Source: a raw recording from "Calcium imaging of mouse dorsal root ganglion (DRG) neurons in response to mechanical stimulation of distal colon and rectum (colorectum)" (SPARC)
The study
The authors image whole dorsal root ganglia (DRG), ex vivo and still connected to the mouse colorectum, during distension, mucosal shear and chemical stimulation, to characterise colorectal sensory neurons and map their locations.

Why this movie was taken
It is one of many recordings across ganglia, mice and stimuli, not chosen for its content. It shows the L1 DRG of a male mouse (20.8 weeks, zymosan group). VGLUT2 sensory neurons express GCaMP6f (brighter when calcium rises); widefield. The stimulus, read from the file name, is fluid flow along the colorectal lining; onset times are not recorded. Top: fluorescence, reduced in size. Bottom: same field, aligned, showing each spot's rise over baseline relative to its surroundings (black none, white 4%), lightly smoothed in space and time. The bottom panel hides field-wide changes; focus shifts, movement or debris can light it up, and rings or crescents during tissue shifts are probably dust. 175 frames, one in 12 of 2100 kept, over about 35 s (timing inferred from this mouse's other recordings); brief events can be missed. Scale unknown.

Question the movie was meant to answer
Do any neurons in this ganglion change calcium during mucosal shear, and if so which, where and when?

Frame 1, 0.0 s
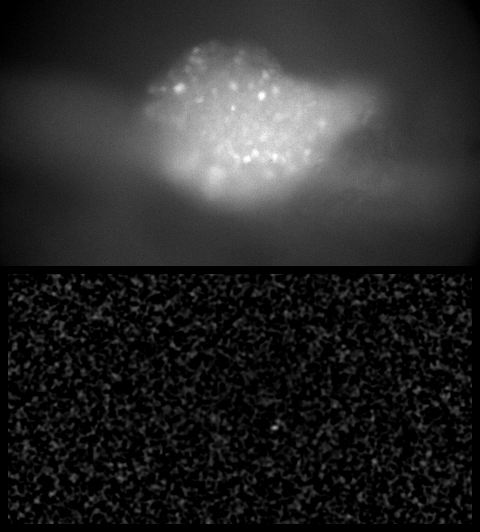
This is the L1 dorsal root ganglion, where sensory neuron cell bodies sit clustered between the spinal root and the peripheral nerve, whose blurred trunks leave on either side. Each neuron is pseudounipolar, with one axon that splits toward the spinal cord and the periphery. From other work, only a small share of L1 neurons reach the colorectum, through the lumbar splanchnic nerves. Flow along the lining should open mechanically gated channels in sensitive endings. The resulting spikes can invade the soma and open voltage-gated calcium channels, so GCaMP6f brightens there within tens of milliseconds and fades over a few hundred or more. Zymosan treatment, commonly used to sensitise colorectal afferents, may lower their threshold.

The ganglion is now mostly quiet. Its bright round somata, scattered along the upper margin and in a row near the lower one, reflect resting calcium, reporter level and focus, not firing. The exception is one soma toward one end of that lower row, which already stands a few percent above its baseline while the rest of the map shows only noise. It may be firing spontaneously, finishing an earlier transient or already responding to flow; with onset unknown, one frame cannot decide.

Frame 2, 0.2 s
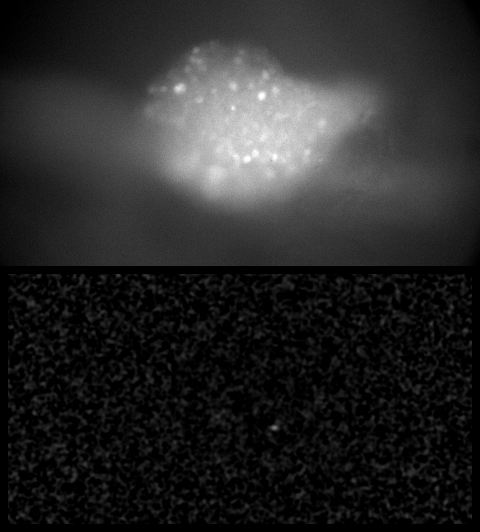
The ganglion stays quiet over this fifth of a second, and no new neuron joins in. The one candidate, in the lower row of somata, is still above its baseline in the same place, so it is not a single-frame flicker. It looks slightly weaker, but the background noise has dropped too, so this is not good evidence that the neuron is pumping calcium out.

The source is probably a small, dimmer soma touching a bright one. The rise is compact, about three quarters as wide as that bright soma, and centred at its edge rather than on the small dark speck nearby. The ganglion has not shifted noticeably between the two samples, so calcium is a better explanation than movement beside the speck. The same spot is also active in this ganglion's other shear and distension recordings, and it moves with the tissue when the field shifts, as a cell should.

A signal that persists over two samples would fit GCaMP6f still reporting a recent spike or short burst, or a soma whose calcium is simply higher now than in its baseline period. Nothing yet links it to flow in the colorectum.

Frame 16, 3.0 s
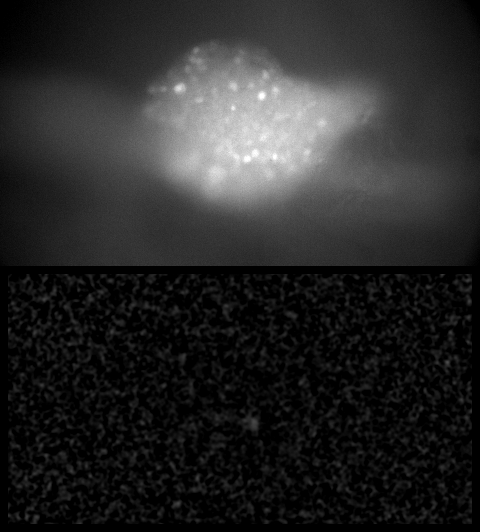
The first candidate clears most of its calcium within about a second. Its signal halves by 0.6 s, lingers faintly until about 2.0 s and is lost by 2.4 s. A quick fall with a faint tail fits a brief burst whose calcium is then pumped out, and argues against the lasting elevation I suggested earlier. The rise itself was not recorded.

A soma beside the middle of the lower row then brightens by about 3% in the single sample at 1.4 s. This could be one spike, which GCaMP6f reports and loses within a few hundred milliseconds, but a one-sample flicker cannot be told from a passing artefact. Toward the far end of the row from the first candidate, a broad haze of about 0.4% persists and fades only slightly; it is too diffuse to assign to a neuron.

From 2.4 s a second source begins to load calcium in the middle of the lower row, and by 3.0 s it stands about 1% above baseline, between two bright somata. A faint band joins it briefly at 2.6 s. The tissue is steady throughout, so movement is an unlikely cause. The blurred outline would fit a soma deeper than the focal plane, though a sharper rise is needed to be confident. No neuron here can yet be called shear-responsive.

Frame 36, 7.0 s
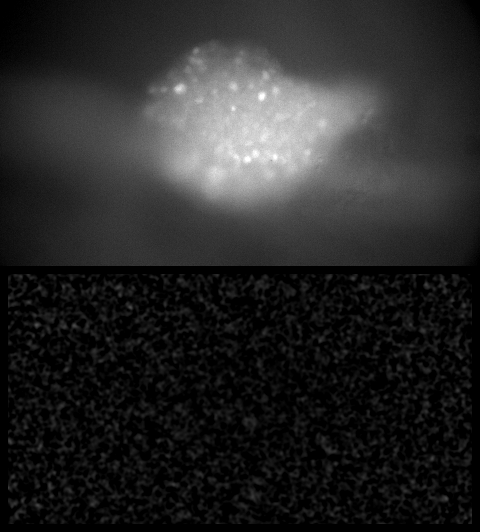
A second neuron, in the middle of the lower row, has now probably completed most of a calcium transient. The weak patch seen at 3.0 s tightens into a compact spot, peaks at roughly 2% near 4.4 s and is halved by about 5.6 s. A small remnant of about 0.4-0.5% is still there from 6.4 to 7.0 s, so clearance is not quite finished. The tissue is steady during the rise and other bright somata stay at baseline, so drift is unlikely.

The rise takes about two seconds and the fall longer, slower than GCaMP6f usually reports for a single spike. In similar ganglia this indicator separates spikes up to about 4 per second and merges them by 8 per second (PMC6513768). The neuron therefore probably fired a train, loading calcium through voltage-gated channels until firing slowed and pumps and mitochondria cleared it. Out-of-focus light probably dilutes the percentage. The spot is nearly twice as wide as either of the two bright somata it overlaps, so the firing cell may be a dimmer, deeper neighbour.

A single active neuron fits sparse colorectal innervation, but spontaneous firing after zymosan fits equally well without a flow onset.

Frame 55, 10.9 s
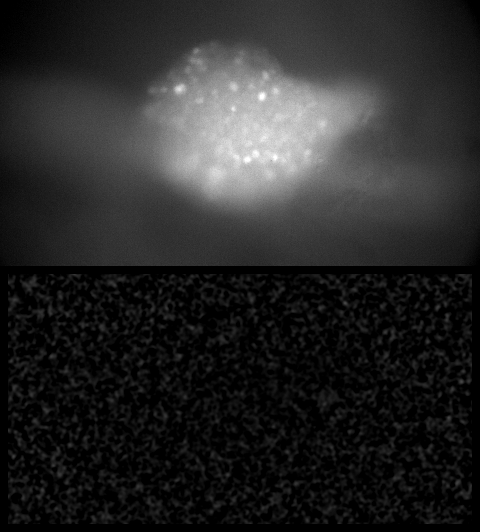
The second neuron, in the middle of the lower row, probably fires again, but more weakly. After almost reaching baseline by 7.6-8.2 s, its spot returns within about half a second, peaks near 9.1 s at just under 1%, then fades slowly until it is lost by about 10.9 s. The source lies in the same place as before while other bright cells stay flat, which makes real calcium entry there more likely than drift. The smaller rise would fit fewer spikes loading less calcium, although a peak between samples could have been missed.

Two unequal transients about 4.6 s apart could mean irregular ongoing firing, perhaps promoted by zymosan, or a flow response that adapts. The matching position gives no sign that two touching somata fired in turn. The first candidate has not reappeared. By 10.9 s the ganglion is quiet; a very faint haze near its tapering end barely exceeds noise, so it does not count as a recruited neuron.

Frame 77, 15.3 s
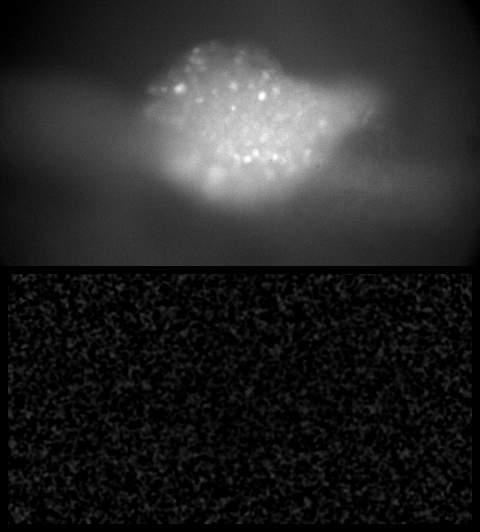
The ganglion stays quiet for these four seconds: no soma rises above the noise in any sampled frame, and the bright cells keep their resting pattern. The second neuron, in the middle of the lower row, does not fire detectably again. Its two transients were about 4.5 s apart, so a regular rhythm would have brought a third near 13.4 s, but its site is flat at 13.1 and 13.9 s. This argues against steady rhythmic bursting and leaves irregular spontaneous firing or a brief response that has adapted.

The faint haze near the tapering end does not develop, so it was probably noise.

Silence here does not show that the neurons are insensitive to shear. Flow may not be on, few of these cells may reach the colorectum, and single spikes may load too little calcium, or decay too quickly, to be caught between samples.

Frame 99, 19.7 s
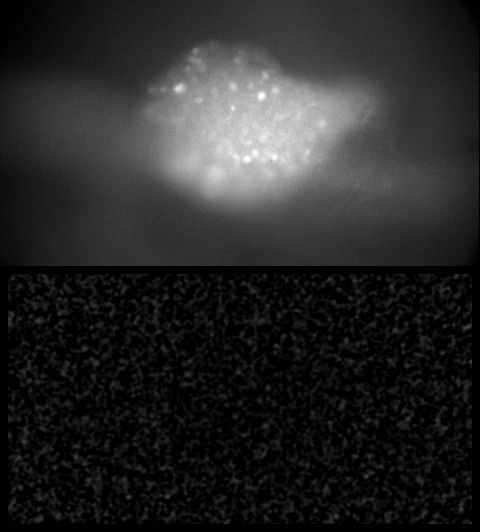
The ganglion stays silent for another four seconds. No soma, including both earlier candidates in the lower row, rises above the noise in any sampled frame, and the bright cells keep their resting pattern.

The second neuron has now gone more than nine seconds without a detectable transient, about twice the gap between its first two. This further weakens steady rhythmic firing. It fits a short cluster of spontaneous bursts, or a response to flow that adapted early. If flow is still on, the neuron is not signalling it with sustained firing strong enough to see here. If flow has stopped or not yet begun, the silence says nothing about shear sensitivity.

No other neuron has been recruited, so there is still no sign of a group of somata responding together, which would be better evidence of a shared stimulus. Isolated spikes could still be missed between samples or lost in out-of-focus light.

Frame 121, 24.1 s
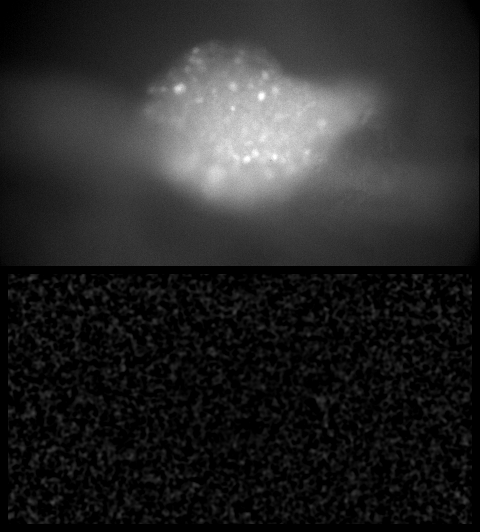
The ganglion remains silent for a further four seconds. Neither candidate in the lower row fires detectably, and no other soma shows a rise that lasts from one sample to the next. The second neuron has now been quiet for about 14 s, so its two transients look increasingly like an isolated episode rather than part of ongoing firing.

At 24.1 s a faint, irregular streak appears near the ganglion's margin, below the tapering end. It is barely above noise, present in only this sample and not shaped like a soma, so it is not evidence of a recruited neuron. A slight shift of the tissue edge could produce it; a compact rise and decay in the next samples would be needed to suggest firing.

The unchanged resting pattern of the bright cells suggests that the preparation and focus are stable, so a burst as strong as the one at 4.4 s should still be visible if it lasted as long.

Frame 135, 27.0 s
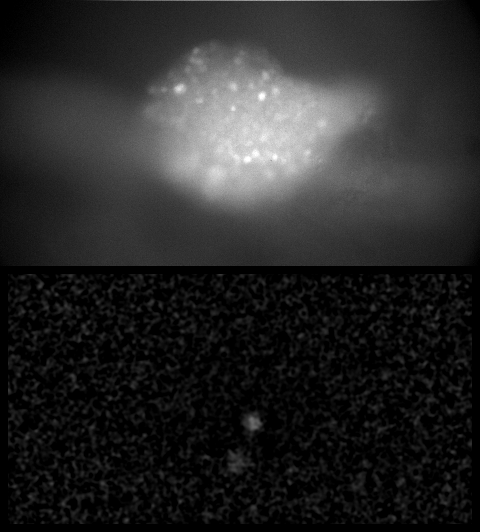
Two places in the ganglion are now probably raising calcium together. The second neuron, in the middle of the lower row, is active again after about 17 s of near-silence, so calling its transients an isolated episode was premature. Its compact spot goes from barely detectable at 26.6 s to about 1.3-1.5% at 27.0 s, a steeper rise than the one before 4.4 s, which would fit a denser spike train.

Closer to the lower margin, a broader patch emerges at about 25.7 s and strengthens to roughly 0.7%. Its slow growth and blurred outline suggest a third neuron, deeper than the focal plane; the same place is sharper and brighter in this ganglion's recordings at another focal depth. The ganglion shifts slightly near 26.6-27.0 s, but the third site had already risen, similar small jitter in the preceding seconds lit neither site, and other bright somata stay flat, so movement alone is an unlikely cause.

Starts about a second apart could reflect flow reaching different endings or thresholds, or chance spontaneous firing. A faint spot near the tapering end at 26.6 s does not persist.

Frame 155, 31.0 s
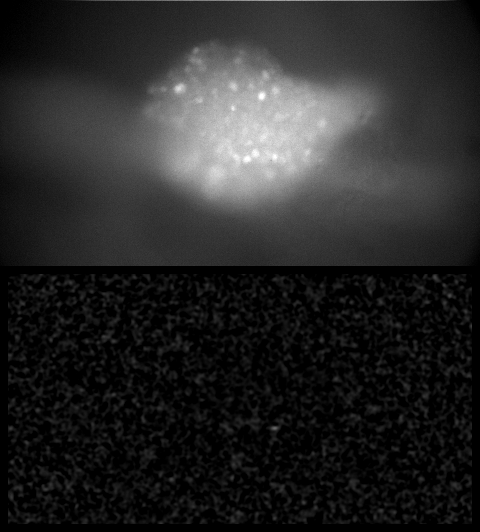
The second neuron, in the middle of the lower row, sustains its strongest activity since its early episode, then falls nearly quiet. Its signal peaks at roughly 2% near 27.8 s, weakens to less than half by 29.0 s, recovers to about 1.3% at 29.4 s and is almost lost by 31.0 s. This would fit two spike bursts, with calcium partly cleared between them and the second burst renewing entry through voltage-gated channels.

The probable third neuron, nearer the lower margin, peaks at about 0.7% near 27.2 s, holds a lower plateau of about 0.5% until 29.6 s and then fades. Its drawn-out signal suggests continued low-rate firing rather than one short burst.

The first candidate now probably fires again. After some 27 s without a clear signal it starts to rise near 29.4 s and holds about 1% from 30.4 to 31.0 s, as a compact spot in the same place as at the start. The tissue is steady during this rise, and the small jitter earlier in the recording lit nothing there, so calcium entry is more likely than movement beside the dark speck.

Three sites active within about five seconds could share a drive such as flow, but their different onsets and durations, and the missing flow onset, leave independent spontaneous firing equally open.

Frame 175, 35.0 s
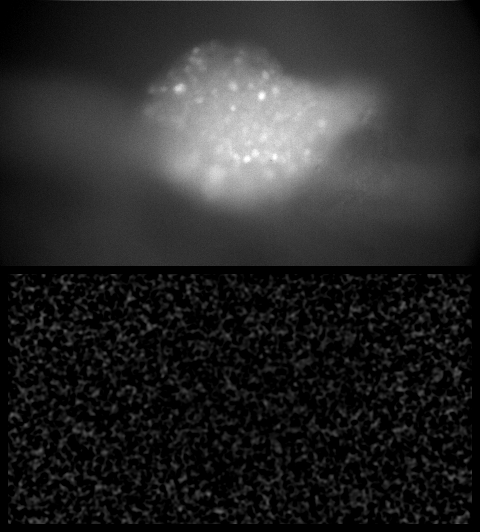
The first candidate keeps firing as the other two neurons fall silent. Its calcium stays near 1.0-1.2% until 32.2 s, dips to about 0.4% at 33.0 s, recovers to about 0.9% at 33.4 s and sinks toward baseline by 35.0 s. Calcium being partly cleared and then renewed would fit successive bursts in one small soma. The spot keeps its place and compact shape while the tissue is steady, so movement is a poor explanation.

The second neuron does not fire detectably again. At the lower edge of the third neuron's patch a weak spot of about 0.6% appears at 32.6-33.0 s, perhaps a brief return of that cell. A fainter haze of under 0.4% beside the row at about 29.6-33.4 s is too close to noise to count as another neuron. The stronger noise everywhere at 35.0 s probably reflects less time-averaging at the end of the recording, not calcium.

Over the whole movie, the second neuron is the clearest case of firing (about 2.4-7, 8.6-10.5 and 26.6-31 s). The first is also probably real (0-2 and 29.4-34.6 s) and the third somewhat less certain (25.7-31 s). This sparse activity would suit the few L1 neurons expected to reach the colorectum, but without flow onset times, shear responses cannot be told from spontaneous firing, perhaps promoted by zymosan.

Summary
The L1 ganglion houses pseudounipolar sensory neurons. Spikes from their peripheral endings can invade the soma, open calcium channels and brighten GCaMP6f; pumps and mitochondria then clear the calcium. Over 35 s nearly all visible neurons stayed at baseline, including most bright ones, whose brightness reflects reporter level, resting calcium and focus. Three sites probably fired. The clearest, the "second neuron" in the middle of the lower row, rose from about 2.4 s, peaked at roughly 2% near 4.4 s and had nearly cleared by 7-8 s. It rose weakly again at 8.6-10.5 s, then stayed silent until 26.6 s. A stronger episode peaked near 27.8 s, partly recovered at 29.4 s and was almost over by 31.0 s. The slow rises suggest spike trains rather than single spikes. The first candidate, a small soma touching a bright one in the same row, was already raised at 0 s, cleared by about 2 s, and was active again at 29.4-34.6 s with a dip at 33.0 s. A broader patch nearer the lower margin, probably a deeper third neuron, was active at 25.7-31 s, with a possible brief return near 32.8 s. A one-sample jump in another soma of the row at 1.4 s may be a single spike or an artefact. Movement explains none of the three sites well: they stayed dark through similar small jitter at other times.

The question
The movie answers this partly. Three neurons probably change calcium: the second, in the middle of the lower row, at about 2.4-7, 8.6-10.5 and 26.6-31 s (clearest at 4.4 and 27.8 s); the first candidate, further along that row, at 0-2 and 29.4-34.6 s (clearest at 0.0 and 32.0 s); and, less certainly, the third, nearer the lower margin, at 25.7-31 s (clearest near 27.2 s). The frame at 15.3 s shows the ganglion quiet. All three places are also active in this ganglion's other shear recording and in its two probable distension recordings. That supports real cells, and could mean colorectal afferents sensitive to both stimuli or cells that fire whatever the stimulus. Whether any responds to mucosal shear cannot be decided: flow onset is unknown, and nothing here shows that these cells reach the colorectum. Silence elsewhere does not prove insensitivity, because brief or deep events could be missed.

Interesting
1. The second neuron fires in unequal episodes separated by about 16-17 s of silence, and the first by about 27 s. This could mean irregular spontaneous bursting or repeated flow responses that adapt. Confidence is high that the second fires, moderate for the first, low on the cause. Test with repeated, time-stamped flow and no-flow periods, then silence the peripheral nerve with lidocaine, which has been used to expose spontaneous firing in imaged ganglia (PMC11017743).

2. Three sites became active within about four seconds near 26-30 s. They may share a stimulus; coupling through satellite glia, increased in mouse ganglia after colonic inflammation (PMC4602093), is more speculative. In the other recordings of this ganglion the second and third sites are active many seconds apart, so fixed coupling is unlikely and chance overlap is plausible. Confidence is low. Test for repeated co-activation in longer recordings, and add a gap-junction blocker.

3. The second neuron's spot is nearly twice as wide as the two bright somata it overlaps and is stronger at another focal depth, so its source is probably a dimmer cell beneath them; the first candidate also seems to be a dim cell beside a bright one. If so, resting brightness is a poor guide to which neurons are active. Confidence is moderate. Test with confocal or two-photon imaging and colorectal retrograde tracing.

4. Another soma, strongly active in the probable distension recording at this focal plane, stays silent here. It could be tuned to stretch rather than shear, or simply inactive in these 35 s. Confidence is low. Test by alternating timed distension and flow.

